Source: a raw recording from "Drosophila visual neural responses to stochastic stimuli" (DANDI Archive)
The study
The authors alter ion channel expression in single cell types of the fly motion-detection circuit and ask how the timing of excitatory and inhibitory inputs relates to the speed tuning of motion detection. Mi1 neurons are excitatory medulla inputs to the direction-selective T4 cells.

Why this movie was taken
It is one of many recordings of visual neurons in flies with or without channel manipulations, made while the flies viewed visual stimuli; it was not chosen for what it shows and may be uneventful. A living female Drosophila with RNAi against the potassium channel slowpoke in Mi1 is imaged in the optic lobe by two-photon microscopy (930 nm). Mi1 expresses GCaMP6f, which brightens as calcium rises. One grey fluorescence panel; no structures are labelled. The clip is an excerpt (raw frames 6879-7658 of 11577), 0 to 59.69 s, 195 frames, each averaging 4 raw frames (about 0.31 s at the stated 13 Hz; a series header says 3 Hz, taken as an error), so faster changes are blurred. Slight smoothing, fixed contrast, enlarged 2x. Frames appear already motion-corrected, so jumps or black margins can occur; bleaching is not corrected. Stripes or uniform flicker are probably stray stimulus light. The stimulus and its times are not stored; scale is not recorded; orientation may be rotated or mirrored.

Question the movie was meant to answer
Does the calcium signal of Mi1 neurons with reduced slowpoke change over time during a visual stimulus session, and if so where and how?

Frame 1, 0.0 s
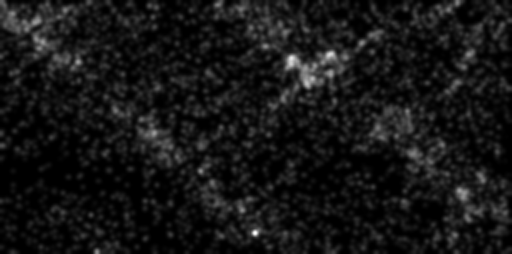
Mi1 neurons are columnar cells of the medulla, about one per point in visual space. In earlier work, light silences L1, whose glutamate inhibits the ON pathway, so Mi1 depolarises; but ON responses need GABA-gated chloride channels (Rdl) as well as the glutamate-gated channel GluClα, so the sign change is spread over several synapses (PMC6845231). Mi1 then passes this ON signal, by acetylcholine, from its terminals in the deep medulla to T4 dendrites, where its timing relative to other inputs helps set speed tuning. Slowpoke is a BK channel, opened by depolarisation and calcium together, that lets potassium out and helps end depolarisation. Its loss might therefore prolong or enlarge Mi1 calcium responses, but this clip has no control fly for comparison.

At this moment most Mi1 processes appear to hold little calcium: GCaMP6f is barely above noise along two broken bands, probably rows of arbors from neighbouring columns within two of the layers where Mi1 branches. Which layers they are cannot be told without labels. One compact cluster of swellings is clearly brighter, with thin, faint processes leading away on either side, and it lies roughly in line with the shorter band, so it probably belongs to that layer. It could have higher calcium, more indicator or simply more membrane in the focal plane; a single frame cannot separate these. The close-up band shows only weak patches, so it serves as a low baseline. Whether the fly is seeing a stimulus now is unknown.

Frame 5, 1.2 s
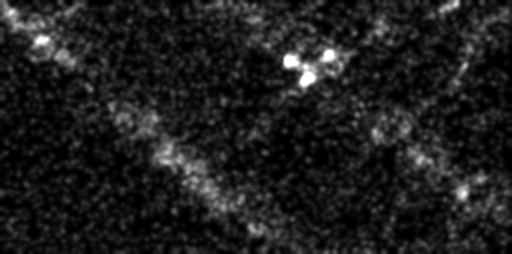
Calcium is probably rising in many Mi1 columns together. The cluster leads: two swellings brighten by 0.3 s and a third stands out by 0.6 s, and after little further gain at 0.9 s all three are brightest at 1.2 s, when they are partly clipped. The thin process running through the cluster does not brighten steadily with them and is faint at the end. This fits calcium entering through voltage-gated channels concentrated at synaptic swellings, with less change in the connecting neurite. However, that neurite's coming and going also suggests small focus shifts, which could account for part of the gain.

The long layer band gains at least as much in proportion: its signal nearly doubles by 1.2 s, and a spot in the arbors beyond its upper end lights up only then. The tissue between the arbors also brightens slightly, so stray light may add a little, but far less than the band gains. A shared ON input could depolarise many columns, though no stimulus record ties this to light. GCaMP6f can rise faster than this stepwise climb, so calcium may be building over repeated or sustained depolarisation. Weaker BK braking could favour that, but this clip cannot show it.

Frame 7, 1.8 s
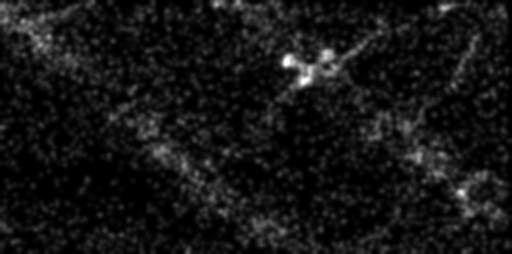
Calcium is probably falling again in many Mi1 processes, mostly between 1.5 and 1.8 s. The three swellings stay bright at 1.5 s and then dim together. The long layer band starts to fade earlier and is patchy by 1.8 s, when the bright spot in its upper part is also gone. If input has weakened, Mi1 would repolarise, calcium channels would close, and pumps and exchangers would clear the calcium. A fall over a few hundred milliseconds is plausible for GCaMP6f. Mi1 could still repolarise through other potassium channels or leftover slowpoke.

Not every structure fades: the shorter band deeper or shallower in the medulla keeps much of its patchy signal. The neurite through the cluster becomes clearer as the swellings dim, the reverse of the previous interval. This strengthens the focus-shift explanation and weakens the earlier suggestion that calcium rose preferentially in swellings. Calcium change and tissue movement probably both contribute.

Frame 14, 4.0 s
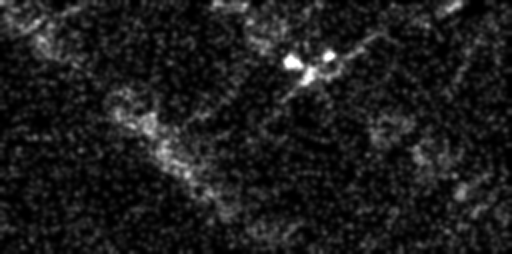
Calcium probably rises again in Mi1 arbors of the long layer band, after staying low until 2.5 s. The band is clearly fuller by 3.1 s and stays up through 4.0 s, when its brighter patches concentrate in the upper and middle columns; the lowest columns fall back after 3.1 s. The three swellings also rebound by 3.1 s, but dip at 3.7 s and recover at 4.0 s while the band holds. Renewed ON input could depolarise the upper and middle columns, and the band's sustained signal suggests repeated or continuing drive. Slow GCaMP6f decay or weaker BK braking could help to hold it up.

The shorter band does not share the rise: its overall signal stays about level, although it looks patchier by 4.0 s. So it gives no sign of an opposite response. A rounded arbor beside the cluster and a thin neurite leading toward the long band come into view as the upper columns gain, while another neurite fades. That favours tissue tilting or shifting through focus as a substantial contributor. The tissue between the arbors stays almost constant throughout, so stray light does not explain the rise, but the band's gain cannot be read as calcium alone.

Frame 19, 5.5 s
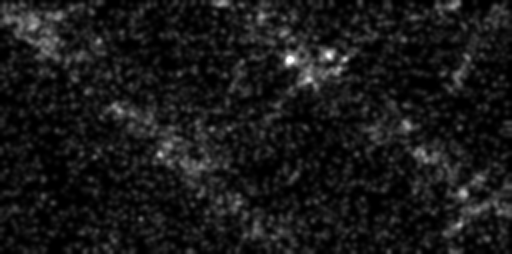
Calcium is probably falling again in the Mi1 arbors of the long layer band. The band holds its signal through 4.6 s, drops by 4.9 s, and is reduced to scattered patches by 5.5 s. Weakening ON input would let these columns repolarise, close their calcium channels and clear calcium, with GCaMP6f's own decay stretching the fall. So the elevated state does end despite reduced slowpoke, although without a control its duration cannot be judged as prolonged.

The cluster behaves differently: its swellings dim at 4.9 s, rebound at 5.2 s and dim again at 5.5 s, while the neurite through it fades and returns with them. That shared flicker fits movement through focus. The band keeps fading during the 5.2 s rebound, which favours a real calcium decline there. Movement still contributes, because thin neurites near the shorter band become clearer at 5.5 s. The shorter band and the arbors beyond the long band's upper end keep their patchy signal, so the decline is not uniform across Mi1.

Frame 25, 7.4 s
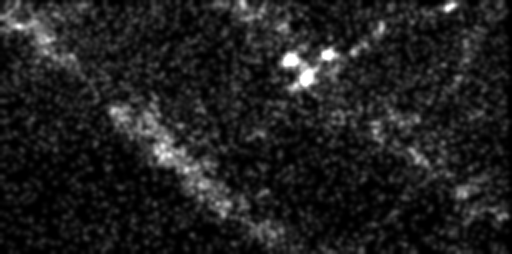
Calcium probably surges in many Mi1 columns together between 7.1 and 7.4 s, the clearest candidate response so far. Until then the long layer band stays low and patchy, faintest around 6.2 to 6.8 s; it then fills almost end to end in one step, most strongly in its upper and middle columns. The three swellings brighten sharply in the same step, as do spots along the neurite leading away from them. A shared ON input that relieves L1's inhibition could depolarise these columns together, opening calcium channels; GCaMP6f is fast enough for this rise.

The tissue between stays dark, which argues against stray light. That neurite was already visible from 5.8 s while the swellings stayed moderate, so focus alone explains the surge less well than earlier changes, although some movement remains. The shorter band gains little, perhaps because its arbors receive different input or sit partly out of focus. The low period before the surge shows that these cells can return to low calcium despite reduced slowpoke.

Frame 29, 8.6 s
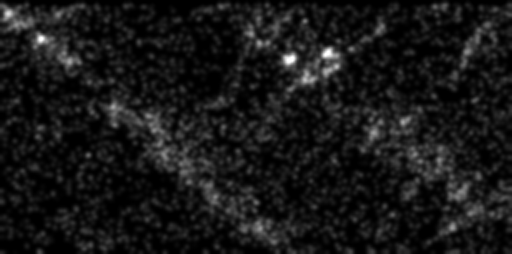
Calcium probably peaks in the Mi1 columns at 7.7 s and then drains. The long layer band gains a little more after 7.4 s, thins from 8.0 s and is much weaker by 8.6 s, so the high state lasts well under a second and the fall takes about one. This fits ON input weakening: Mi1 repolarises, calcium channels close, and pumps and exchangers clear calcium, with GCaMP6f's decay stretching the fall. The fast rise and slower decline strengthen the case for a real response. Repolarisation still occurs with reduced slowpoke, perhaps through other potassium channels or leftover BK.

The three swellings hold until 8.0 s and then dim; they are clipped at this contrast, so their true peak and early fall are hidden. By 8.6 s one has given way to smaller profiles and new thin neurites appear, so a focus shift adds to the late fall. The shorter band appears to fill at 7.7 s, but the tissue between brightens by nearly as much in the same frame, so most of that gain is probably stray light and not delayed calcium. This brightening may mean that the display has begun to flicker.

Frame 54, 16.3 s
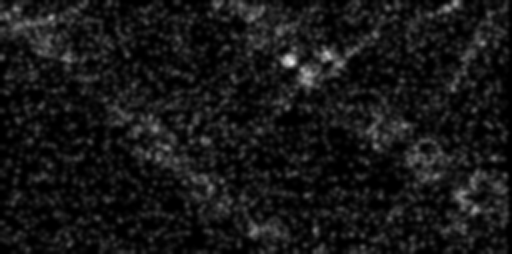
Mi1 calcium probably rises twice more, weakly, and then settles low. The long layer band rebounds at 8.9 s, falls to its lowest at 10.5 s, rises again at 11.7 to 12.0 s with the three swellings, and stays faint from 12.3 to 16.3 s. Brief ON inputs could depolarise these columns before they repolarise and clear calcium. The sparse end state suggests calcium is not held high despite reduced slowpoke.

The tissue between the arbors flickers brighter and darker until about 12 s and is then nearly constant. Such uniform flicker is probably stray stimulus light, so the rises may fall within a stimulus period and the quiet stretch in a pause. Stray light explains part of the 8.9 s rebound, but hardly the 12.0 s signal, when that tissue is dark.

In the cluster, focus contributes as well: the neurite runs through it continuously at 11.1 s, then breaks up, and one "swelling" resolves into a loop. All the swellings are weaker at 16.3 s, when calcium may also be lower. The shorter band separates into rounded arbors with dark centres by 16.3 s. These are probably Mi1 branches around unlabelled processes of single columns, cut obliquely, so their appearance reflects geometry more than activity.

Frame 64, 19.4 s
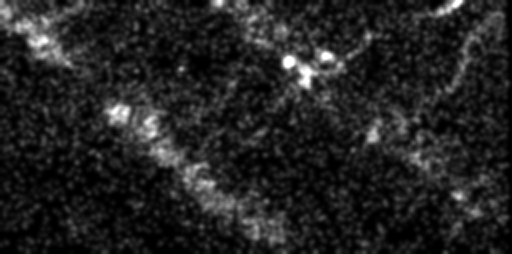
Mi1 calcium probably surges across many columns again, between 18.8 and 19.4 s. Until then the long layer band stays faint and patchy, with no gradual build-up. It brightens at 19.1 s, partly with stray light in the tissue between, and then fills nearly end to end at 19.4 s while that tissue darkens again. It appears as a row of separate blocks, probably the arbors of single columns, which are strongest toward the upper end and extend into the arbors beyond it. The three swellings and the neurites around the cluster brighten as well. A shared ON input that lifts L1's inhibition would depolarise the columns together and open their calcium channels.

The pattern repeats the 7.4 s surge in strength and in the smaller gain of the shorter band, which makes a chance focus shift less likely. Movement still contributes: that band's ring-like arbors have given way to spots. The tissue between begins to flicker again at about 17.5 s, after some 5 s of steady light, so the surge probably falls in a second stimulus period. The low baseline beforehand shows that calcium stays down between surges despite reduced slowpoke.

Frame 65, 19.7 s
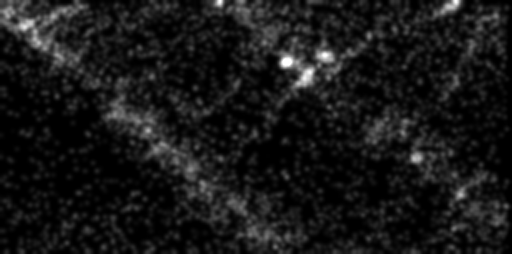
Mi1 calcium probably falls quickly across all the arbors in view. Within one sample the bright single-column blocks of the long layer band give way to a dimmer, diffuse yet nearly continuous band, losing most of the gain of 19.4 s. The arbors beyond its upper end, the rounded arbor beside the cluster and the shorter band all dim in the same step, as expected if a shared input ends: Mi1 repolarises, calcium channels close, and pumps and exchangers clear calcium. GCaMP6f can lose much of its signal in 0.3 s. The tissue between darkens too, so fading stray light accounts for perhaps a quarter of the drop.

Focus adds something. The loop in the cluster opens into a straighter neurite, a forked process appears beyond the band's upper end, and one spot in the shorter band is replaced by another farther along. The three swellings dim only modestly, perhaps because they were clipped. This fall is faster than after the 7.4 s surge, when the input may have lasted longer. With light, focus and calcium mixed, the fast end cannot be used to judge slowpoke's effect on decay.

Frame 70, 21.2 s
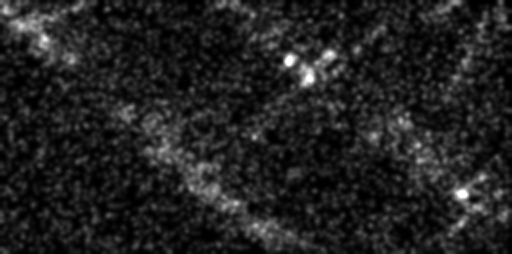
Mi1 calcium probably settles low by 20.0 s, stays low to 20.9 s, and then jumps in many columns at 21.2 s. The low stretch fits repolarised columns clearing calcium after the 19.4 s event. At 21.2 s the long layer band brightens by more than half in one step, the arbors beyond its upper end and the three swellings brighten, and the shorter band gains along its length, with one varicosity its brightest point. Renewed ON input could open calcium channels in all these places, which makes this the likely onset of another shared response.

The tissue between brightens only slightly, so stray stimulus light adds little to the band's gain. The flicker in that tissue that resumed near 17.5 s continues, so the stimulus is probably still running. Focus contributes at the varicosity: it changes from elongated to rounded to a branch point with radiating processes, and it had begun brightening before the rest. The forked process beyond the band's upper end and the cluster's lower neurite also return, so the plane has probably drifted back toward that of 19.7 s.

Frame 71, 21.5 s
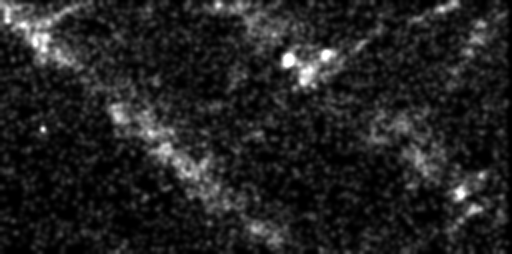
Mi1 calcium probably continues to surge, and the long layer band now matches its level at 7.4 and 19.4 s. The new gain is mainly in its upper half and in the arbors beyond that end, while the lower end, which rose first, gains no more. One column's arbor in the upper half becomes a compact bright block. ON input reaching the lower columns slightly earlier than the upper ones could produce this sequence, as could stronger drive to the upper columns. The three swellings and the rounded arbor beside them brighten in the same step, so the rise is shared across many columns. The tissue between darkens meanwhile, which argues against stray light.

Movement contributes: the band sits slightly displaced, a dark margin appears at one edge, and the neurite leaving the cluster becomes traceable much farther, as expected if more of it enters the plane. It is unlikely to produce such a broad gain alone. The shorter band holds most of its signal, but its varicosity dims slightly as the long band gains, so its 21.2 s brightening was probably partly focus.

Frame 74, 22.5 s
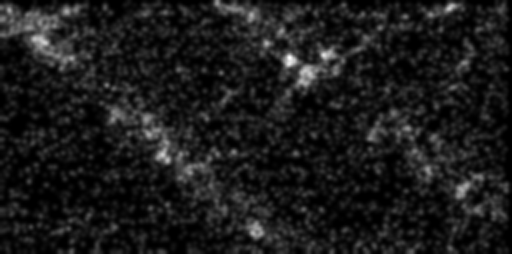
Mi1 calcium probably surges a second time and then drains. The long layer band dims at 21.8 s and returns to its former height at 22.2 s, when the arbors beyond its upper end are brighter than at any earlier moment; the rounded arbor beside the cluster and the three swellings follow. All are much dimmer by 22.5 s. Two brief ON inputs in quick succession could depolarise these columns, which then repolarise and clear calcium. The tissue between is brightest at 21.8 s, when the band dips, so stray light works against this pattern and cannot cause it. The final fall takes out over half of the gain in 0.3 s, much as after 19.4 s, which GCaMP6f allows.

Movement probably contributes. The compact column block seen at 21.5 s is lost and does not return with the rebound, when thin, branched outlines appear instead; thin processes beside the cluster become clearer as its swellings fade. The shorter band's varicosity dims without fully recovering. The raised state lasted about a second as separate pulses, so it cannot be used to judge slowpoke's effect on decay.

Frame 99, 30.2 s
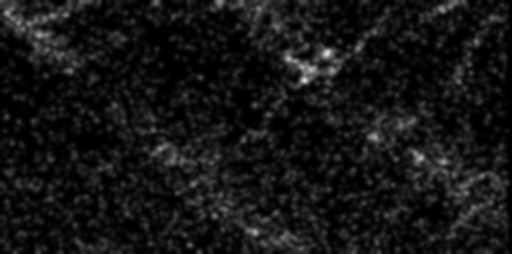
Mi1 calcium stays low for about 4.5 s and then probably rises twice in many columns. From 22.8 to 27.1 s the long layer band is faint and steady, as expected if these columns are repolarised. It begins to fill at 27.4 s, is bright at 27.7 to 28.0 s, sags at 28.3 s, is nearly continuous again at 28.9 s, and is sparse by 30.2 s. The three swellings and the arbors beyond the band's upper end follow, and the shorter band gains too. Shared ON input could open calcium channels across these columns in two pulses. They are weaker than those at 19.4 and 22.2 s, and calcium returns to a low level within about a second of the last one despite reduced slowpoke.

The tissue between is steady through the quiet stretch and starts to flicker at 27.4 s, about 10 s after its previous start, so the display probably alternates roughly 5 s of stimulus with 5 s of pause. Stray light inflates the 27.7 s peak, especially in the shorter band. Movement contributes again: a neurite beyond the shorter band becomes distinct as the long band fills, that band's spots give way to ring-like arbors at 28.9 s, and the cluster shows thin, branched outlines at 30.2 s.

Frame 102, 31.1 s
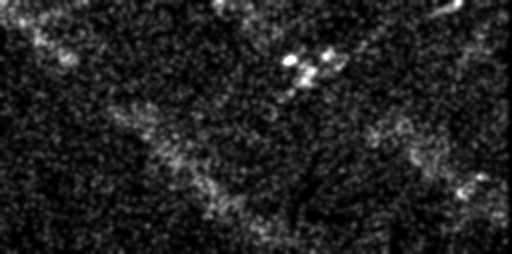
Mi1 calcium probably jumps moderately in many columns together between 30.8 and 31.1 s. The long layer band stays weak through 30.8 s, then fills along most of its length in one step, as do the arbors beyond its upper end. The three swellings and a neurite segment beyond the cluster brighten in the same step. Shared ON input lifting L1's inhibition could depolarise these columns and open their calcium channels, and GCaMP6f can rise this fast. The band stays clearly below its level in the 7.4, 19.4 and 22.2 s surges.

The shorter band gains too, so its arbors are probably not consistently unresponsive. However, its diffuse signal is already present at 30.8 s, and the spots at its far end brighten at 30.5 s, fade, then return, which points partly to focus. The tissue between brightens at 31.1 s as part of the continuing flicker, and stray stimulus light probably supplies about a third of the long band's gain and more of the shorter band's. The swellings gain far more than that. Whether calcium stays up, and hence anything about slowpoke's braking, cannot be judged from this onset.

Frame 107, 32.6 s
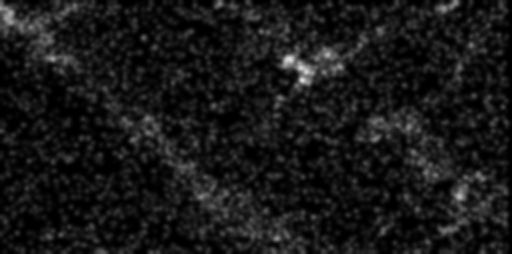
Mi1 calcium is probably draining from the long layer band after the 31.1 s jump. The band holds its signal at 31.4 s, when the arbors beyond its upper end are brightest, then thins from 31.7 s to a faint but traceable strip at 32.6 s. The tissue between has already darkened at 31.4 s while the band stays up, so stray light explains little of that rise. As ON input weakens, Mi1 would repolarise, calcium channels would close, and pumps and exchangers would clear calcium. The fall takes about a second, much as after the 7.4 s surge, so calcium again comes down despite reduced slowpoke; without stimulus times or a control, slowing cannot be judged.

The three swellings dim less steadily and remain the brightest Mi1 structures. Their connecting neurites sharpen at 31.4 s and break up at 31.7 s, so focus contributes there. The shorter band stays patchy, with no clear matching decline, which weakens the case that it shared the response.

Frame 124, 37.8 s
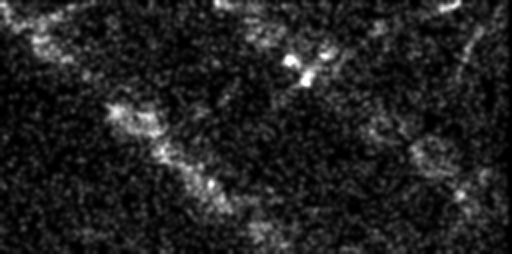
Mi1 calcium probably surges across many columns between 37.2 and 37.8 s, after more than 4 s of low signal. From 33.5 to 37.2 s the long layer band only flickers weakly, as expected if its columns are repolarised, so calcium again stays down between events despite reduced slowpoke. It begins to fill at 37.5 s and by 37.8 s is bright in blocks, probably single-column arbors, matching the 19.4 and 22.2 s surges. The three swellings jump at 37.5 s and the arbors beside the cluster gain too. The tissue between brightens slightly at 37.5 s but not further at 37.8 s, when the band gains most, which argues against stray light. Shared ON input opening calcium channels fits this rise over two samples.

Focus contributes: the neurite leaving the cluster, clear at 36.9 s, is broken at 37.8 s as a lost swelling returns, and the shorter band shows a ring-like arbor with only a modest gain. The surge comes just as the tissue between starts to flicker again, about 10 s after the flicker that began near 27.4 s. All the strong surges so far fall within these flickering periods, spaced 10 s apart, so they are probably visual responses, although not every period brings one of the same strength or at the same delay.

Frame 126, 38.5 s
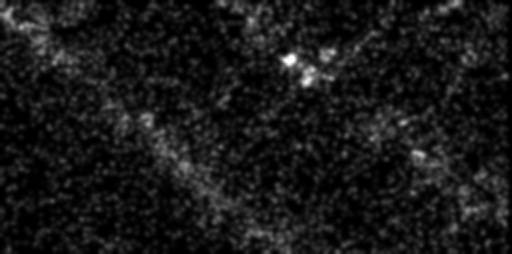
Mi1 calcium is probably draining from the long layer band after the 37.8 s surge. The bright column blocks dim markedly by 38.2 s, although the band stays nearly continuous, and only a faint strip remains by 38.5 s. One upper column's ring-like arbor is still recognisable at 38.2 s while dimmer, so this first step probably includes a real calcium fall and not only a change of plane. As ON input weakens, Mi1 would repolarise, calcium channels would close, and pumps and exchangers would clear calcium. Most of the fall takes about 0.7 s, similar to the earlier declines, so calcium again comes down despite reduced slowpoke; without a control, slowing cannot be judged.

Focus adds to the later step: that ring shrinks to a small spot, and the neurite leaving the cluster appears as a thin process. The three swellings dim less, perhaps because they are clipped. The shorter band's ring-like arbor gives way to diffuse signal and then a compact spot, which is mostly movement.

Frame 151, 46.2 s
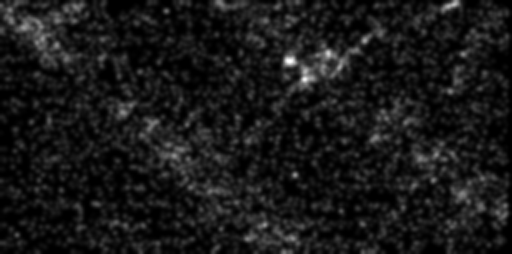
Mi1 calcium probably makes a few small rises and then settles to a low level. The long layer band is a little fuller at 39.7 s, partly in column-sized blocks, and dips at 40.6 s. From about 41.8 to 42.2 s it gains slightly while the three swellings and the arbors beyond its upper end brighten more clearly. Its lower columns stay raised from about 39 to 42 s while the upper ones are low, so the columns are not all driven alike. Weak ON input to some columns could do this. By 42.5 s the signal has dropped, and it stays sparse and steady through 46.2 s, so the low state again returns and persists despite reduced slowpoke.

The tissue between flickers until about 42 s and is then nearly constant, so the small rises probably fall in the stimulus period and the quiet stretch in the pause. Stray light cannot explain the 42.2 s signal, when that tissue is dark.

In the cluster, movement probably dominates between these rises: one swelling resolves into a loop, and the neurite leaving it is distinct at 40.9 and 46.2 s but faint at several moments between. The shorter band's bright spot shifts along it and then is lost, again more like focus than calcium.

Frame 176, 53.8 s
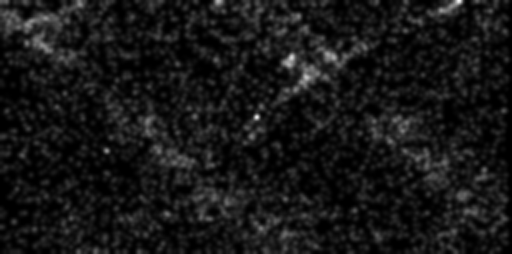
Mi1 calcium probably rises moderately across many columns of the long layer band and then falls. The band is weak until 47.7 s, steps up at 48.0 s, peaks at about 48.3 s and again at about 51.1 s with smaller ups and downs between, thins by 52.6 s and is reduced to scattered patches by 53.8 s. The three swellings follow roughly, brightest at 51.1 s and clearly dimmer by the end. Repeated brief ON inputs could depolarise these columns until they stop and calcium is cleared. The raised state lasts about 4 s, but its separate small peaks make it a poor measure of BK braking.

The tissue between flickers from about 47.4 to 52 s, the next stimulus period in the 10 s rhythm, and the raised state nearly coincides with it. Stray light lifts the 48.0 and 48.6 s signal, but the band is also raised when that tissue is dark at 49.5 s, so light alone does not explain it. Focus contributes: different neurites around the cluster and beyond the shorter band sharpen at different times. However, the neurite running from the cluster toward the long band is visible at both 48.6 and 53.8 s, while the band is much dimmer at the later time, which favours some real calcium decline. The shorter band gains as well, most clearly at 50.8 to 51.1 s.

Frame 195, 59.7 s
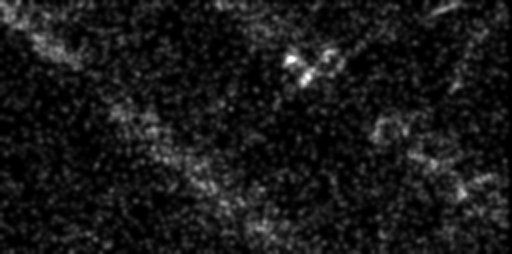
Mi1 calcium probably stays low until about 57.2 s and then rises modestly and unevenly in many columns of the long layer band, without a sharp surge. The upper columns gain briefly at 54.8 s, while the tissue between is steady. The whole band is fuller at 57.8 s, drops by 58.5 s, returns at 58.8 s, drops again at 59.1 s and is partly back at 59.4 to 59.7 s. Brief ON inputs could depolarise these columns in this stop-and-go way. The tissue between flickers again from about 57.5 s, the next stimulus period in the 10 s rhythm, and its brightest frames match most of the band's peaks, so stray light probably exaggerates them.

Focus contributes throughout. The neurite leaving the cluster fades as one swelling resolves into a loop, another neurite appears beyond the shorter band, and that band's diffuse signal gives way to a spot and then a ring-like arbor. The swellings' gain by 57.8 s is therefore only partly attributable to calcium.

Overall, calcium probably rises in these Mi1 cells mainly when the display flickers and falls back in each pause despite reduced slowpoke, but whether the knockdown alters its timing cannot be judged.

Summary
Mi1 neurons relay ON signals through the columns of the medulla to T4. In earlier work, light silences L1 and Mi1 depolarises, through glutamate- and GABA-gated chloride channels together (PMC6845231); calcium entry then supports transmitter release, and potassium channels such as slowpoke help end depolarisation. In this movie, Mi1 calcium probably rose and fell repeatedly in many columns of the long layer band. Four episodes were strongest, each reaching about 2.5 times the quiet level after subtracting background: 7.4 to 7.7, 19.4, 21.5 to 22.2 (two peaks) and 37.8 s. The falls took from 0.3 s to about a second. Smaller rises came at about 1.2, 3.1 to 4.6, 8.9, 11.7 to 12.0, 27.7 to 28.9, 31.1, 42, 48 to 51 and 57.8 s. The tissue between the arbors, probably lit by stray stimulus light, flickered for about 5 s and then stayed steady for about 5 s, with a 10 s period. Every rise except that at 3.1 to 4.6 s fell within a flickering period. Three swellings brightened with the band but stayed visible between events. Tissue movement through focus altered neurites, loops and ring-like arbors throughout, so only part of the signal change reflects calcium.

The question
Yes, probably. Mi1 calcium changes over time, most convincingly in the upper and middle columns of the long layer band, the arbors beyond its upper end and the three swellings. The 7.4, 19.4, 22.2 and 37.8 s frames show these bright, compared with 6.8, 18.8, 23.7 and 37.2 s. The band's mean signal was about a third higher in flickering than in steady periods from 12 s on, with no matching difference in the tissue between. The shorter band also gained on average in the flickering periods, but less in the strong surges. The flicker suggests a repeating visual stimulus drives the rises, but its content is not stored, and single peaks are mixed with stray light and focus. Without matched control responses, the movie cannot show whether reduced slowpoke alters response size or duration; it shows only that calcium still falls quickly.

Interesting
1. In the strong surges the upper columns of the long band reached roughly three times their quiet level, the lower columns less than twice, and the shorter band about one and a half times. Columns viewing different parts of the stimulus, or Mi1 compartments in different layers, might respond differently; the shorter band might also sit partly out of focus. Confidence is moderate for the contrast and low for its cause. Volumetric imaging with a calcium-insensitive red marker and layer landmarks could test this.

2. Rises clustered in the 10 s rhythm of background flicker, but peak size varied from strong (7.4, 19.4, 21.5 to 22.2, 37.8 s) to weak (28, 48, 58 s). A stimulus that differs from one period to the next would explain this; adaptation or behavioural state could too. Confidence is high for the rhythm, moderate for a visual cause and low for the source of the variation. Logging stimuli and fly movement, and recording in darkness, would separate these.

3. The swellings remained bright while the band was faint, as at 32.6 s. They could have higher resting calcium, slower clearance or simply more membrane and indicator. Confidence is high for the contrast and low for its cause. A ratiometric or lifetime calcium sensor, compared with control flies, could distinguish these.

